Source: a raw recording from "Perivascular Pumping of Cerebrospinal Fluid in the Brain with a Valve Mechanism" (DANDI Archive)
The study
The authors imaged penetrating branches of the middle cerebral artery in living mice by two-photon microscopy at two depths (0 and 100 µm), with air puffs to the whiskers to study blood-flow responses to neural activity. They ask how arterial wall motion relates to movement of cerebrospinal fluid along the spaces around these vessels.

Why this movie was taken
It is one of many recordings in the collection, not chosen for what it shows, and may be uneventful. Female C57BL/6JRj mouse, 87 days old; deeper plane, 100 µm (from the session name; the file's stock description says 0 µm). FITC dye in the blood makes vessel lumens bright, so lumen width reports diameter; the vessel wall and the surrounding fluid are not labelled. One grayscale panel: the artery is the round profile near the centre, in cross-section, with other vessels around it. Baseline 0-30 s, air puffs 30-60 s, no stimulus 60-89 s (protocol timing). Each of the 178 frames averages 57 raw frames (about 0.5 s), so heartbeat pulsation is not resolved. Contrast is fixed; motion and bleaching are uncorrected; comb-like edges are a scan artefact. Enlarged 3x; scale not recorded; the picture may be rotated or mirrored.

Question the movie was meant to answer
Does the artery's diameter or shape change across the baseline, air-puff and post-stimulus periods, and if so, when and how?

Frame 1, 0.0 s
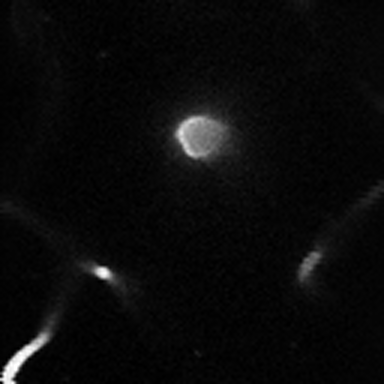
The penetrating arteriole carries blood from the brain surface down into the cortex, and here it is cut across its path about 100 µm deep. FITC fills only the plasma, so the lumen is visible, while the endothelium, the smooth muscle ringing it, the perivascular fluid and the surrounding neurons and astrocytes all fall within the dark surround. Smooth muscle tone sets lumen width. In other work, active neurons, interneurons and endothelium relax that muscle through signals such as nitric oxide, prostanoids and potassium, and the arteriole widens within a second or two; slow spontaneous tone changes also occur at rest. The air puffs from 30 s will test whether whisker input does this here, and a widening wall would be expected to press on the fluid space around it.

Now, at the start of baseline, the arteriole is open and perfused, its lumen nearly round but slightly drawn out on one side, where the edge is softer, probably because the vessel runs obliquely there. The brighter rim probably marks red-cell-poor plasma along the wall, with red cells excluding dye from the core. Thinner neighbouring vessels, probably capillaries, pass in and out of the plane. One frame gives a reference width, but cannot show how constricted the muscle is.

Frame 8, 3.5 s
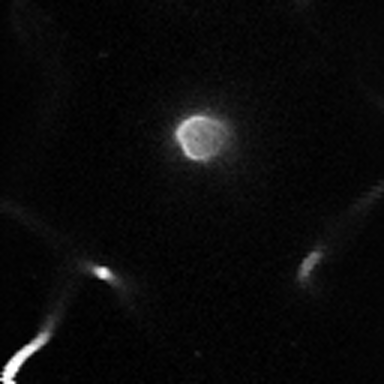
The arteriole is widening at rest, well before any air puff. Its mean lumen width climbs step by step from the first frame and is about 6% greater by 3.5 s, which is several times the flicker between neighbouring frames. The edge nearest the lower capillaries and the soft side move out most, but the upper edge and the crisp wall move out too, so the lumen grows on most of its border. The neighbouring capillaries keep their positions and spacing, which argues against the tissue sliding or the scan field rescaling, although a small focus shift could still add to it.

This fits a modest loosening of smooth muscle tone under steady blood pressure. In other work, much of the spontaneous drift of cortical arterioles follows small body and face movements [PMC8802326], and the start of scanning might also rouse the animal; neither can be seen here. The resting width is therefore not fixed, and any puff response must exceed this drift.

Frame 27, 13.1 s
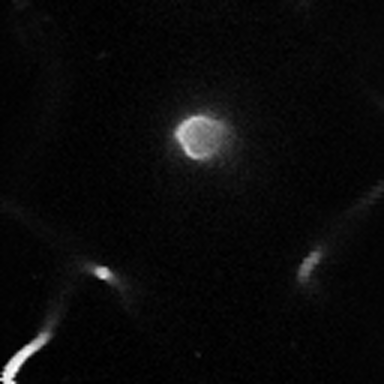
The arteriole gives back much of its early widening, as smooth muscle probably regains a little tone. The lumen is widest between about 4 and 8 s, then narrows slowly and is roughly 3% smaller by 12-13 s. The soft side, the edge facing the lower capillaries and the crisp wall all draw in, while the upper edge moves less. Each step is as small as the flicker between neighbouring frames, but the steps run the same way for about five seconds, so this is a weak, slow constriction rather than noise.

The early widening was therefore one swing of a slow change in resting tone, out and back over roughly ten seconds, as weak vasomotion would produce. The capillaries stay in place and filled with plasma dye, so sideways tissue motion is not the cause; a small focus shift is harder to exclude. Slow wall motion of this size would move only a little perivascular fluid. Heartbeat pulsation is averaged out and cannot be judged.

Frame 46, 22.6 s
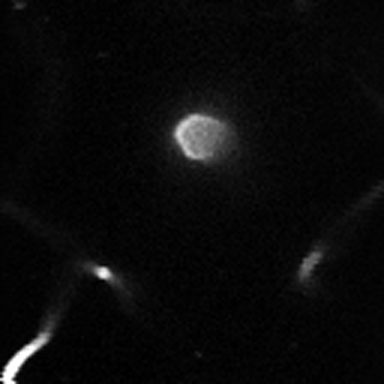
The arteriole keeps close to its resting tone, with only a slow, slight relaxation as the baseline nears its end. The lumen is at its narrowest near 13.6 s, then regains about 2% by 22.6 s, mostly along the crisp wall and the soft side, while the edge toward the lower capillaries hardly moves. This repeats the earlier slow swing at a smaller size, so weak vasomotion is the simplest reading. The angular outline persists, with one crisp side and one soft side, so the shape probably reflects how this segment sits in the tissue rather than a passing contraction of part of the muscle ring.

The nearby capillaries keep their positions and brightness. Toward the edge of the field, however, one out-of-focus haze fades while a small vessel profile slowly brightens, so the imaging plane may be drifting slightly in depth. Resting tone has so far wandered by only a few percent, moving little perivascular fluid. A convincing puff response should be larger, sustained and visible on every side of the lumen.

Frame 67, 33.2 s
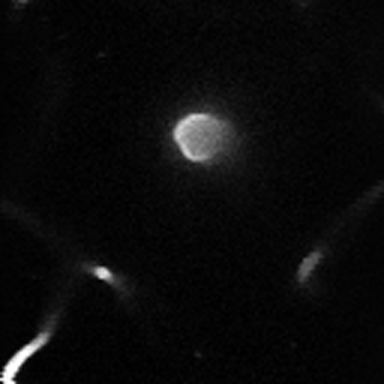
The arteriole has probably begun to dilate in response to the whisker puffs. Its lumen stays within about 2-3% of its resting width through the end of baseline and until 32.7 s, then at 33.2 s it is abruptly some 5% wider than over the preceding seconds. The edge toward the lower capillaries, the crisp wall and the opposite edges move outward by similar amounts, and only the soft side lags. The capillaries hardly shift, so sideways tissue motion does not explain a lumen that grows on several sides at once.

The delay of about three seconds fits neurovascular coupling: in awake mice, most whisker-evoked arteriole dilations begin one to three seconds after the puff starts [PMC7758506]. Active neurons and endothelium would lower smooth muscle calcium, and blood pressure would push the relaxing wall outward. The angular outline persists, so the muscle ring seems to loosen all round. If so, the wall is starting to encroach on the unlabelled perivascular space. In size the change only matches the early drift so far, but it came in one half-second step.

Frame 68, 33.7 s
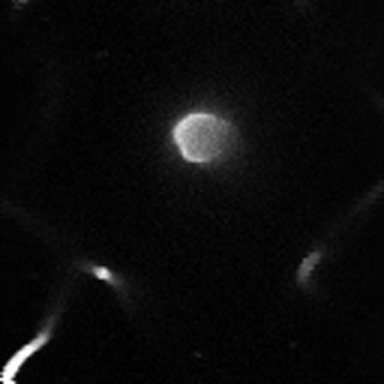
The arteriole is dilating fast: within another half second its mean lumen width gains about 6% more, reaching roughly 12% above its late-baseline width. This single step is larger than all the slow drift seen at rest. The crisp wall, the upper edge, the soft side and the edge toward the lower capillaries all move outward by comparable amounts, as expected when relaxing smooth muscle yields to blood pressure around the whole ring. The timing, between three and four seconds after the puffs began, fits a building neurovascular response.

The neighbouring capillaries shift sideways by about 1% of the arteriole's width and keep nearly the same brightness, far too little to account for wall movement on every side. A depth shift along a tilted vessel would mainly slide the profile rather than enlarge it this quickly and evenly. Brain movement, perhaps from the mouse reacting to the puff, could still add a little. The perivascular fluid is not labelled, so its displacement is inferred, but a wall moving this far this fast would be expected to push some of it away.

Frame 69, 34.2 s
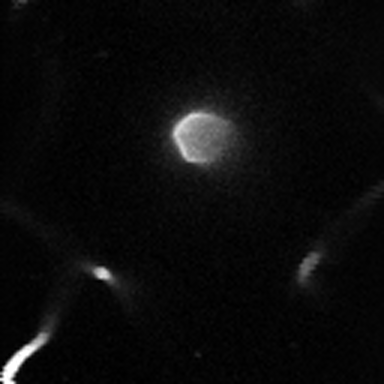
The arteriole reaches a strong dilation about four seconds into the puffs. Its lumen gains roughly another 4% and is now some 16% wider than in late baseline, which is about a third more cross-sectional area. The soft side and the edge toward the lower capillaries move out most in this half second, while the crisp and upper walls follow by a smaller amount. Three consecutive steps in the same direction on every side are what relaxing smooth muscle under blood pressure would produce.

The lower stretch of the crisp wall still looks fairly straight between its two corners, but the wall as a whole has moved out as far as the others since the puffs began, and the lumen has become slightly rounder. That side is therefore not stiff or held back. The capillaries move only slightly, together and in one direction, so the tissue around the vessel may be shifting a little while the vessel itself swells. In other work, evoked dilations of cerebral arterioles can reach 20% or more [PMC7441569], so this one is of ordinary size, and it probably narrows the unlabelled perivascular space all round.

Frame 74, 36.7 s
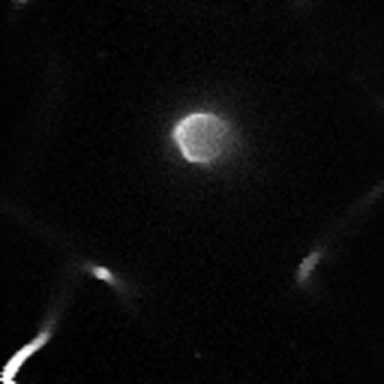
The arteriole has passed a first peak and is narrowing again, although the puffs are still running. Its lumen holds about 16-17% above late-baseline width until 35.2 s, then loses some 5% by 36.7 s. The upper edge, the crisp wall and the edge toward the lower capillaries all draw in together, and the soft side moves least. An inward movement on most sides is a real partial constriction: smooth muscle is regaining tone while the whisker input continues.

This peak about five seconds after puff onset matches other work in awake mice, where whisker puffs made arterioles peak within the first five seconds [PMC9780254]. The partial recovery probably reflects neurons adapting to a repeated stimulus and the early dilating signals fading, neither of which is visible here. The nearby capillaries drift back slightly as the lumen narrows, which fits tissue pushed aside by the swelling vessel and now relaxing, although brain movement could do the same. Any squeeze on the perivascular fluid is probably already easing.

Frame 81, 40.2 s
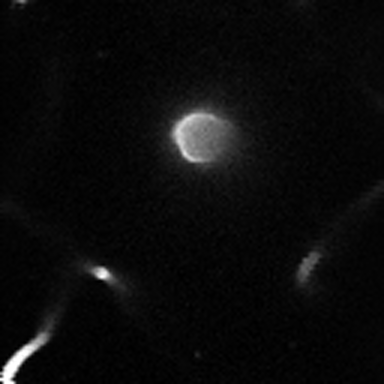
The arteriole dilates a second time during the same puff train. It first keeps narrowing, to about 9% above late-baseline width at 38.7 s, and then widens again to about 15% by 40.2 s. The upper edge moves out most, and the crisp wall and the edge toward the lower capillaries also move outward, while the hazy soft side is too ragged to judge. Smooth muscle therefore regained some tone and then lost it again within about two seconds, without ever returning to rest.

The puffs continue through this whole stretch, so the rebound is not a response to a new onset. It might be renewed neural drive, for example if the mouse whisks or moves, or vasomotion riding on an already relaxed vessel; none of these is visible here. The neighbouring capillaries shift sideways again by about 2% of the arteriole's width and one faint stretch dims slightly, so some tissue motion accompanies the widening, but much less than the wall movement. Each swing should drive perivascular fluid out and let it return, though only the wall is seen.

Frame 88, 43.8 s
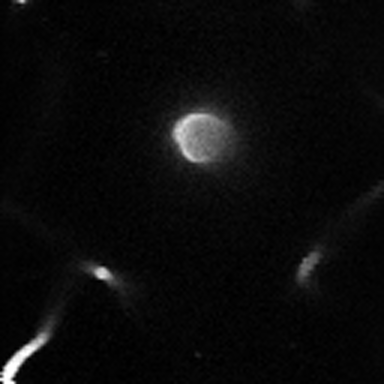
The arteriole completes its second peak and then narrows slowly while the puffs go on. The lumen reaches about 16-17% above late-baseline width at 40.7 s, then loses roughly 5% over the next three seconds, standing near 11% at 43.8 s. The edge toward the lower capillaries, the soft lower side and the upper edge draw in, and the crisp wall moves least. Smooth muscle is regaining tone gradually, more slowly than it gave way.

This fast widening and slower return suits the mechanics: relaxation lets pressure push the wall out within a second or so, while contraction must work against that pressure. The crisp wall's lower stretch varies slightly from frame to frame but shows no lasting dent, so there is no sign of a local band of contraction. The capillaries remain close to where they were. Perivascular fluid pushed aside by the second dilation should now be returning slowly, although it is not labelled.

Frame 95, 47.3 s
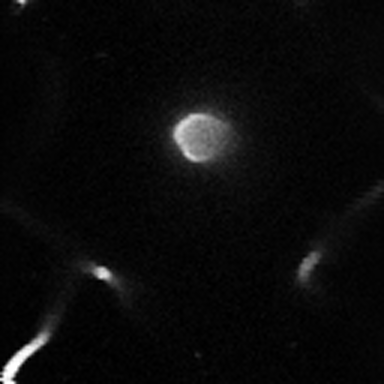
The arteriole keeps narrowing gradually, about seventeen seconds into the puffs. Its lumen falls from roughly 11% to between 7 and 8% above late-baseline width by 47.3 s. The upper edge draws in most, and the crisp wall, the edge toward the lower capillaries and the soft side follow. Smooth muscle is therefore still regaining tone despite continued whisker input, as if the drive to dilate is adapting, yet the vessel has not returned to rest.

The crisp wall's lower stretch looks a little flatter in some frames and fuller in others, within the scatter seen at rest, so it does not report a band of contraction. The capillaries drift slightly back as the lumen narrows. A small vessel profile at the edge of the field brightens over the same seconds; a slow change in imaging depth or a change in its filling could do this, and the movie cannot tell them apart. With the wall retreating slowly, the perivascular space around the arteriole is probably widening again.

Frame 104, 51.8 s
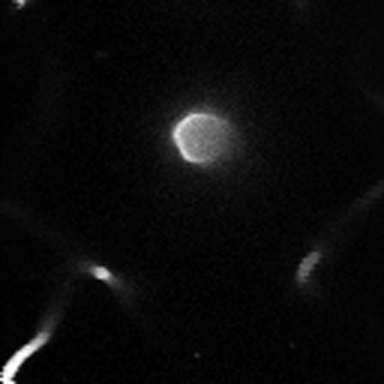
The arteriole dilates a third time, late in the puff period. The lumen settles at about 6% above late-baseline width between 48 and 51 s, then widens abruptly, gaining about 4% by 51.3 s and another 5% by 51.8 s. The crisp wall, the upper edge, the soft side and the edge toward the lower capillaries all move outward, so the whole muscle ring is probably giving way to blood pressure again.

The puffs have been running for over twenty seconds, so this is not an onset response. In other work on awake mice, whisker stimulation lasting 30 s produced a second fall in smooth muscle calcium between 20 and 30 s, with the late dilation amplified by astrocytes [PMC9780254]; slow vasomotion or a movement by the mouse is also possible. None of these signals is imaged. The capillaries shift sideways together as the wall moves out, by a small fraction of that movement, which suggests the tissue is displaced slightly while the vessel swells. The perivascular space is probably being squeezed again.

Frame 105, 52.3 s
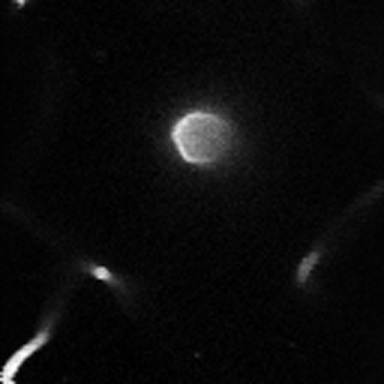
The arteriole is still dilating at 52.3 s, but more slowly. Its lumen gains another 1-2%, reaching about 17% above late-baseline width, which matches the first peak after puff onset. The upper edge, the shoulder above the crisp wall and the edge toward the lower capillaries move slightly outward, while the soft side and the crisp wall hardly change. After two large steps, smooth muscle relaxation is probably close to its limit, and the stretched wall is beginning to balance blood pressure.

No side draws inward, and the profile has grown rather than slid, so a different slice through the vessel does not explain the widening. The lower stretch of the crisp wall bows out slightly compared with rest, making the lumen a little rounder, as expected when an angular vessel fills out. The capillaries have shifted together by about 2-3% of the arteriole's width. A late dilation as large as the first suggests the vessel can still respond after more than twenty seconds of puffs, whatever the drive.

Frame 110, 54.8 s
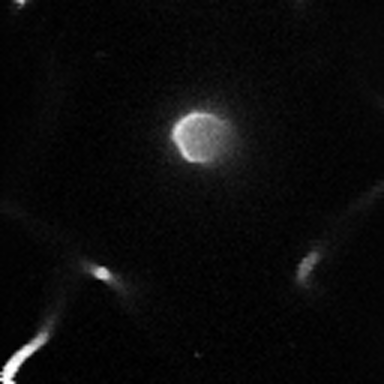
The arteriole reaches its widest point so far and then starts to recover, with the puffs still running. The lumen peaks near 53.3 s at about 18-19% above late-baseline width, roughly 40% more cross-sectional area, and by 54.8 s it has fallen back to 13-14%. After the peak, the edge toward the lower capillaries draws in furthest, and the soft side, the crisp wall and the upper edge also move inward. Smooth muscle is therefore regaining tone around the ring before the stimulus ends.

The shape of this third event repeats the first two: a rise within about two seconds, then a slower return. That pattern argues for repeated bouts of relaxation rather than one steady plateau. The capillaries, which had moved slightly aside at the peak, drift back with the wall, consistent with soft tissue displaced by the swelling vessel or with a small brain movement. In simulations, dilations of this kind exchange much more perivascular fluid with the brain surface than heartbeat pulsation does [PMC7441569]; here only the wall is seen.

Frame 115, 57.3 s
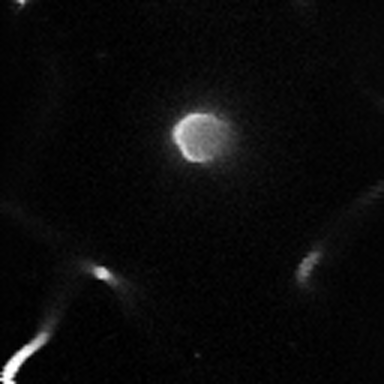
The arteriole continues to narrow through the last seconds of the puffs, though more gently. The lumen goes from 13-14% to about 11% above late-baseline width by 57.3 s, with the crisp wall, the upper edge, the soft side and the edge toward the lower capillaries all drawing in by small, similar amounts. Smooth muscle is regaining tone evenly while the whiskers are still being stimulated, so this recovery does not depend on the puffs stopping.

The vessel nevertheless remains clearly dilated, so there is still widening left to reverse. The lower stretch of the crisp wall looks straight in some frames and slightly flatter in others, within its usual scatter, and does not mark a local contraction. The capillaries sit close to where they were at rest, with a small displacement that shrinks as the lumen does. The wall is retreating slowly, so any perivascular fluid pushed aside earlier would be returning slowly too.

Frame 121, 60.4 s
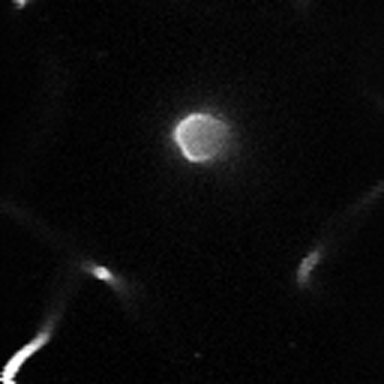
The arteriole is still narrowing as the puffs end, and at 60.4 s it remains about 8% wider than in late baseline. Over these three seconds it loses some 3-4%, the upper edge and the soft upper shoulder drawing in most and the crisp wall and lower edge less. There is no step at the end of the puffs: smooth muscle simply goes on regaining tone along the course it had already taken.

That continuity suggests the last dilation was fading for its own reasons before the stimulus stopped. The vessel has a clear remainder of dilation to lose, and in other work arterioles take several seconds to recover, so further narrowing would be expected. The capillaries keep nearly the same positions. The perivascular space around the arteriole is probably still reopening slowly, but that fluid is not labelled.

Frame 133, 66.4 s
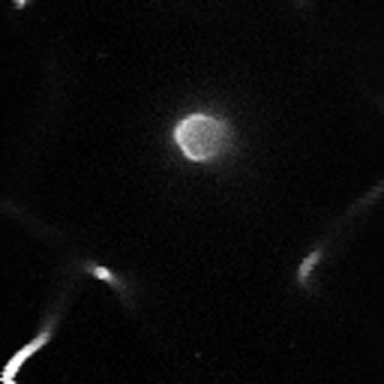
The arteriole narrows a little further in the first six seconds after the puffs should have ended. Its lumen falls from about 8% to about 5% above late-baseline width, and most of that change comes before 64 s. The crisp wall, the upper edge and the edge toward the lower capillaries each draw in slightly, and the soft side also recedes. Movement inward on nearly every side fits smooth muscle slowly regaining tone, and the recovery is flattening as it proceeds.

Each half-second step is within flicker, so this constriction is only clear when several seconds are compared. The crisp wall's lower stretch varies a little between frames without a lasting dent. The capillaries move back slightly toward their resting positions. The vessel has now lost most of the width it gained during the puffs, as a reversible dilation should, but it has not fully returned to rest, and a slow tail of relaxation or a shift in resting tone could explain the remainder.

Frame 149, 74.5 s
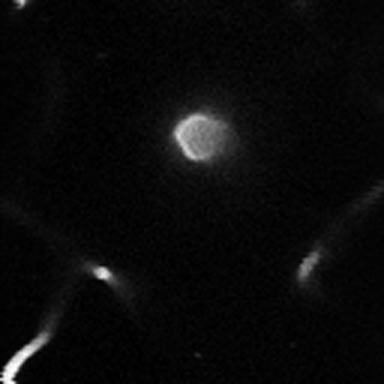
The arteriole has almost stopped narrowing. Between 66 and 72 s its lumen stays near 4-5% above late-baseline width, shows a slight fullness around 73 s, and ends near 3-4% at 74.5 s. The upper edge and the crisp wall barely move, and the edge toward the lower capillaries sits only marginally further in. Smooth muscle tone and blood pressure are close to balance again, with most of the earlier dilation gone.

The small bump near 73 s is about as large as the slow swings seen at rest, so weak vasomotion has probably resumed. Recovery is slow but in the expected direction. The remaining width might be a slow tail of the response or a slightly lower resting tone than before. The outline stays angular, and the changes along the crisp wall's lower stretch are no larger than usual. Slow wall motion is now small, so little perivascular fluid is probably being displaced.

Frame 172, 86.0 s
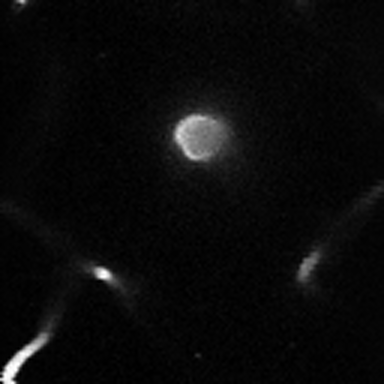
The arteriole settles close to its resting width. Between 75 and 80 s its lumen loses another 1-2%, then it holds about 2-3% above late-baseline width through 86.0 s. That last step shows mainly at the upper edge, with very small inward movement elsewhere. Smooth muscle has therefore regained nearly all the tone it lost during the puffs, so the large dilation has proved reversible, although the final part took some twenty seconds after the puffs should have ended.

The remaining difference is about as large as the slow swings of the resting vessel, so it might be nothing more than vasomotion, or a small lasting change in tone or focus. The lower stretch of the crisp wall looks flatter for a frame at 86.0 s, but the frames just before it look as they did at rest, so there is no sustained local tightening. With the wall nearly still, little perivascular fluid is probably moving on this time scale; heartbeat-driven motion remains untested.

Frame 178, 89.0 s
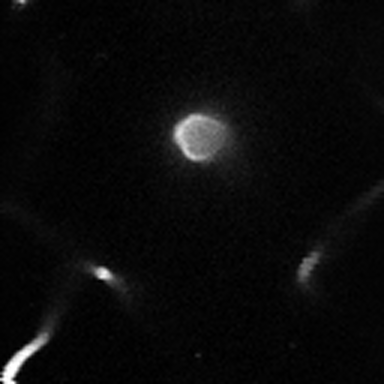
The arteriole ends the recording near its resting tone, with a slight widening in the last two seconds. The lumen goes from about 2-3% to 3-4% above late-baseline width, mainly through small outward shifts of the crisp wall and the edge toward the lower capillaries. This is at the level of the slow drift seen before the puffs, so weak vasomotion is the likeliest cause. The crisp wall's lower stretch keeps its usual, nearly straight course.

Across the three periods, this segment wandered by only a few percent at rest, dilated strongly and repeatedly during the puffs, by about 16 to 19% at each of three peaks, and then recovered slowly to within a few percent of its resting width. The timing of the first widening fits a whisker-evoked relaxation of smooth muscle. Wall motion that large would be expected to displace perivascular fluid, though no fluid was labelled, and heartbeat-driven motion cannot be judged.

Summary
Smooth muscle tone, working against blood pressure, sets the width of this penetrating arteriole. Plasma dye shows only the lumen; muscle, signalling and perivascular fluid are inferred.

At rest the arteriole widened by about 6% in the first 4 s, gave back about 3% by 13 s, and otherwise stayed within 2-3% of its late-baseline width (mean of 10-30 s). During the puffs it dilated three times. The first dilation began about 3 s after puff onset and reached 16-17% by 34.2-35.2 s. The lumen fell to 9% at 38.7 s, rose to about 17% at 40.7 s, fell to about 6% near 49 s, and peaked at 18-19% at 53.3 s, roughly 40% more cross-sectional area. It was already narrowing before the puffs ended, stood near 8% at 60 s and 5% at 65 s, and ended 2-4% above late baseline.

All sides of the lumen moved outward by similar amounts. The capillaries shifted together by only about 2-3% of the arteriole's width, in step with the dilations, so tissue sliding cannot explain them. In other work, tissue around a dilating arteriole moves with its wall [PMC7441569]; a small brain movement could look the same here. A second recording of the same arteriole makes a focus error unlikely: its slice makes one capillary arm far brighter, yet its resting lumen width agrees within 1%, and it too dilated by 13-18% during puffs.

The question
Yes. The diameter changes strongly during the puffs, beginning near 33.2 s and peaking three times, and mostly reverses afterwards. Each rise took about two seconds and each return was slower. The first peak is probably whisker-evoked: a second recording of this arteriole and one at the brain surface in the same mouse also peaked near 35 s, while an arteriole in another mouse reached only about 4%. The later peaks fell at different times in those recordings, so vasomotion, movement or arousal may have shaped them. In awake mice, 30 s of whisker puffs gives an early and a late phase of smooth muscle relaxation, the late one near 20-30 s and amplified by astrocytes [PMC9780254]; the third peak fits that window, but no astrocyte signal is imaged.

The shape changes little. The lumen becomes slightly rounder when dilated and returns to its angular outline, with no lasting dent. Movement of cerebrospinal fluid was not measured. In simulations, dilations of this kind exchange much more perivascular fluid with the brain surface than pulsation does, without driving net directional flow [PMC7441569]. Heartbeat motion cannot be judged.

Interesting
1. The arteriole began about 4% narrow and filled out over the first 4 s, and three other recordings from these mice did the same. Scanning might rouse the animal, or the start of imaging might affect the measurement; capillary positions did not change. I am confident of the pattern, not the cause. Starting the scan well before recording, with a camera on the whiskers, would test it.

2. Three separate dilations occurred during one train of puffs. They might reflect bouts of whisking, or vasomotion released by the stimulus. I am confident of the dilations, not of the drive. Whisker video with smooth muscle calcium imaging would separate these.

3. A small vessel profile at the edge of the field is not visible at 0.0 s, is faint by about 10 s and clear by 28 s, before the puffs. It brightens in steps until about 63 s and then partly fades. A distant out-of-focus haze fades early on, so slow depth drift is probable, though altered filling is possible. Repeated shallow stacks would tell.

